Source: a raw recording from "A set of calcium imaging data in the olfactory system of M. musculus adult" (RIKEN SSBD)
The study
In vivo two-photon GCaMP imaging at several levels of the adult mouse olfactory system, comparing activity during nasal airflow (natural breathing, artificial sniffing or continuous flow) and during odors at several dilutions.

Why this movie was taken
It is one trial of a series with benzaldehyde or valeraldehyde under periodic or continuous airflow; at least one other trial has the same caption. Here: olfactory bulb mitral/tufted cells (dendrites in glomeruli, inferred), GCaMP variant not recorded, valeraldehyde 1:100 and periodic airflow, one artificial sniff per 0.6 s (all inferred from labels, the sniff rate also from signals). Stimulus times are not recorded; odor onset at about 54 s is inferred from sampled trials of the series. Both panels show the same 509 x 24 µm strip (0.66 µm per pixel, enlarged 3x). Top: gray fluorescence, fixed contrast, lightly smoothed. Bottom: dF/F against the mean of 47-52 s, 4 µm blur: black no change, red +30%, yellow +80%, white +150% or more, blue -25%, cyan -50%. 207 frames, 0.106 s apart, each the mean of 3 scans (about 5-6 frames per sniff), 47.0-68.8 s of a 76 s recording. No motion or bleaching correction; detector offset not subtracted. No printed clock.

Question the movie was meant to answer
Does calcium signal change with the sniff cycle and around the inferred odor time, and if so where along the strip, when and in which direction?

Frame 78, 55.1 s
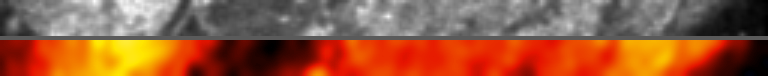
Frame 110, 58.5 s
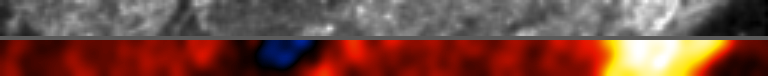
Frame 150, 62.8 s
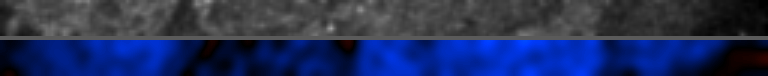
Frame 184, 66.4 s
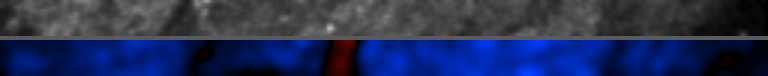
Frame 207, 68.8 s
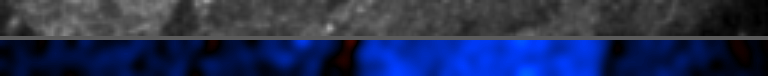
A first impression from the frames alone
The left neighbour rebounds above its pre-odor level while its neighbours are suppressed. Seen: bursts return from about 61.3 s, and the low point also rises. At 62.8 s, with the main territory in a deep trough, most of the left neighbour is near its mean, whereas at the pre-odor trough of 51.4 s it was about 10-15% below. From 63.2 to 65.0 s almost its full width is raised on successive sampled sniffs. By 66.4 s its trough is below the mean again. The notes describe restored bursts but not this raised floor. Inference: reciprocal release from lateral inhibition, as neighbouring glomeruli go below baseline, would give a transient rebound. Rebound firing after inhibition, or an aftereffect of odor on its own receptors, is also possible.

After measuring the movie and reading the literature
One glomerulus pulses harder after the odor ends
In both trials where valeraldehyde was given to one mouse, a patch of its smell centre pulsed more strongly with each puff of air after the odor than before, while the three larger patches around it stayed below their earlier level; in three benzaldehyde trials the same patch was suppressed instead.

The tests that would settle the cause (sensory-axon input, an odor trace, blocked inhibition, a second animal) cannot be run here. What follows is one glomerulus-like territory, N, in apparently one mouse.

Before the odor, every territory in this strip pulses with the artificial sniff. After valeraldehyde ends, the left, main and right territories sit about 23-25% below their earlier mean. N, between left and main, does the opposite: its peak goes from +12 to +23%, its mean from -1 to +5% and its trough from -16 to -12%. Its sniff amplitude in every post-odor window exceeds every pre-odor window, in 2 of 2 valeraldehyde trials. So the change is real, but it is chiefly larger bursts; the raised floor is small and clearest along N's left edge. It lasts at least to the end of the movie, not 66.4 s. In 3 of 3 benzaldehyde movies N is suppressed instead.

Lateral drift, saturation, repeated frames and the dF/F baseline do not explain it. Depth drift is unlikely but not excluded.

Is this release from lateral inhibition? The pattern after valeraldehyde is reciprocal, as that predicts. But the main territory is as depressed after benzaldehyde, and there N falls and recovers with it (rho +0.95 to +0.99, 2 of 2), so its deficit is not sufficient. The left and right territories remain candidates, being depressed only after valeraldehyde. N follows the left territory's deficit with a 1.2-1.8 s lag in Val62 (rho -0.83, -0.92) but not in Val63. Benzaldehyde may also have cut N's own input. I cannot tell.

Rebound after inhibition is weakened: valeraldehyde hardly suppresses N, while benzaldehyde, which does, gives no rebound. A plainer rival stands: N's absolute burst is about 30% smaller before valeraldehyde than before benzaldehyde, and after valeraldehyde it returns to near that larger size. The "gain" may be recovery from an earlier depression. Also against specificity, N's right border rises in mean after both odors.

I favour an odor-specific aftereffect: airflow-driven input is depressed where the odor excited strongly and spared in N, with possible disinhibition. The mechanism is inference.

In print, OFF responses in M/T glomeruli (PMC8474650, a check, the nearest) and rebound firing in juxtaglomerular cells (PMC3578271) are known; M/T suppression has been linked mainly to reduced glutamate input (PMC8059884). What is left as new is the odor-dependent, seconds-long change in airflow-locked bursts beside depressed neighbours. The likely source paper could not be opened, and its Fig 8 and S8 may plot these traces.

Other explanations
1. Release from inhibition as the main cause (about 0.25, counted within the 0.55). For: L, M and Rt are 21-26% down while N rises, in 2 of 2 valeraldehyde trials; lagged inverse relation with L in 1 of 2. Against: absent in the other trial; equal M deficit without rebound in 2 of 2 benzaldehyde periodic trials. Benzaldehyde may have cut N's own input, so this is not decisive.

2. Recovery from an already depressed baseline, for example from earlier trials (0.18). For: N's absolute pre-odor burst is about 30% smaller in the valeraldehyde than in the benzaldehyde trials, and the post-odor burst is close to the latter. Against: the pre-odor amplitude is steady over 7 s and the change begins at odor end in both trials. Trial order and spacing are unknown.

3. Post-inhibitory rebound of N's own cells (0.12). For: part of N (x 257-292) is at or slightly below baseline late in valeraldehyde (0 to -4%). Against: benzaldehyde suppresses the same place by about 25-30% and no rebound follows; the N blocks most suppressed by valeraldehyde do not rebound most (rho +0.26, +0.30).

4. Residual low-dose valeraldehyde, or an OFF response (0.1). For: N has an odor-onset transient of about 50%, and a slow decline of residue could fit the slow rise in Val62. Against: a brief OFF response would not grow over seconds. No stimulus trace exists to exclude residue.

5. Depth motion or processing (0.05). Lateral motion is negligible; bleaching would lower the signal. Adjacent regions move oppositely and sniff amplitude changes, in 2 of 2 trials. Depth movement is not excluded. The dF/F baseline window cannot create it, because absolute burst size also rises. Averaging 3 scans per frame blunts burst peaks and troughs alike before and after; a change in burst shape could alter that slightly. The excerpt stops at 68.8 s, so when the effect ends is unknown.

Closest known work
Nearest opened: PMC8474650 (passages read): two-photon M/T glomerular output in mouse. 62 of 500 glomerular measurements had complex dynamics, including on-and-off responses (28/500), off responses (2/500) and off-activity followed by suppression (2/500). Same: M/T glomerular signal rising after odor end. Left as new: the rise is in airflow-locked bursts, lasts about 7 s, sits beside depressed neighbours, and depends on the odor.

PMC3578271 (passages read): juxtaglomerular neurons with OFF responses, and 4 of 7 odor-inhibited cells that fired above prestimulus rate after odor end. Same: rebound after odor. Differs: single juxtaglomerular cells, previously inhibited; here the odor that gives the rebound hardly inhibits the glomerulus.

PMC8059884 (passages read): M/T suppression nearly always accompanied by suppressed glutamate input, with little evidence for lateral inhibition. Supports an input-level account; no post-odor rebound in the passages read.

PMC8127944 (passages read): cites rebound excitation after inhibition in tufted cells and includes 1 s after the plume. No neighbour comparison in the passages read.

PMC13116878 (passages read): basal glomerular activity partly driven by airflow. No post-odor rebound in the passages read.

PMC7335155 (passages read): receptor antagonism in mixtures; indirect only.

PMC6597857, PMC11908152, PMC6367436: abstracts or openings only.

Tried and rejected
- Artefact from duplicate frames, saturation or lateral drift: rejected.
- Chance fluctuation of N's amplitude: rejected, no overlap of pre- and post-odor 4-cycle windows in 2 of 2 trials.
- Post-inhibitory rebound by block-wise comparison inside N: no sign of it.
- Inverse zero-lag relation between N's mean and its neighbours: not found. Lagged: present with L in Val62, absent in Val63, so neither accepted nor rejected.
- M's deficit as a sufficient cause: rejected by 2 of 2 benzaldehyde periodic trials.
- The reader's end time of 66.4 s: rejected.
- The source paper: searched for, not reachable.

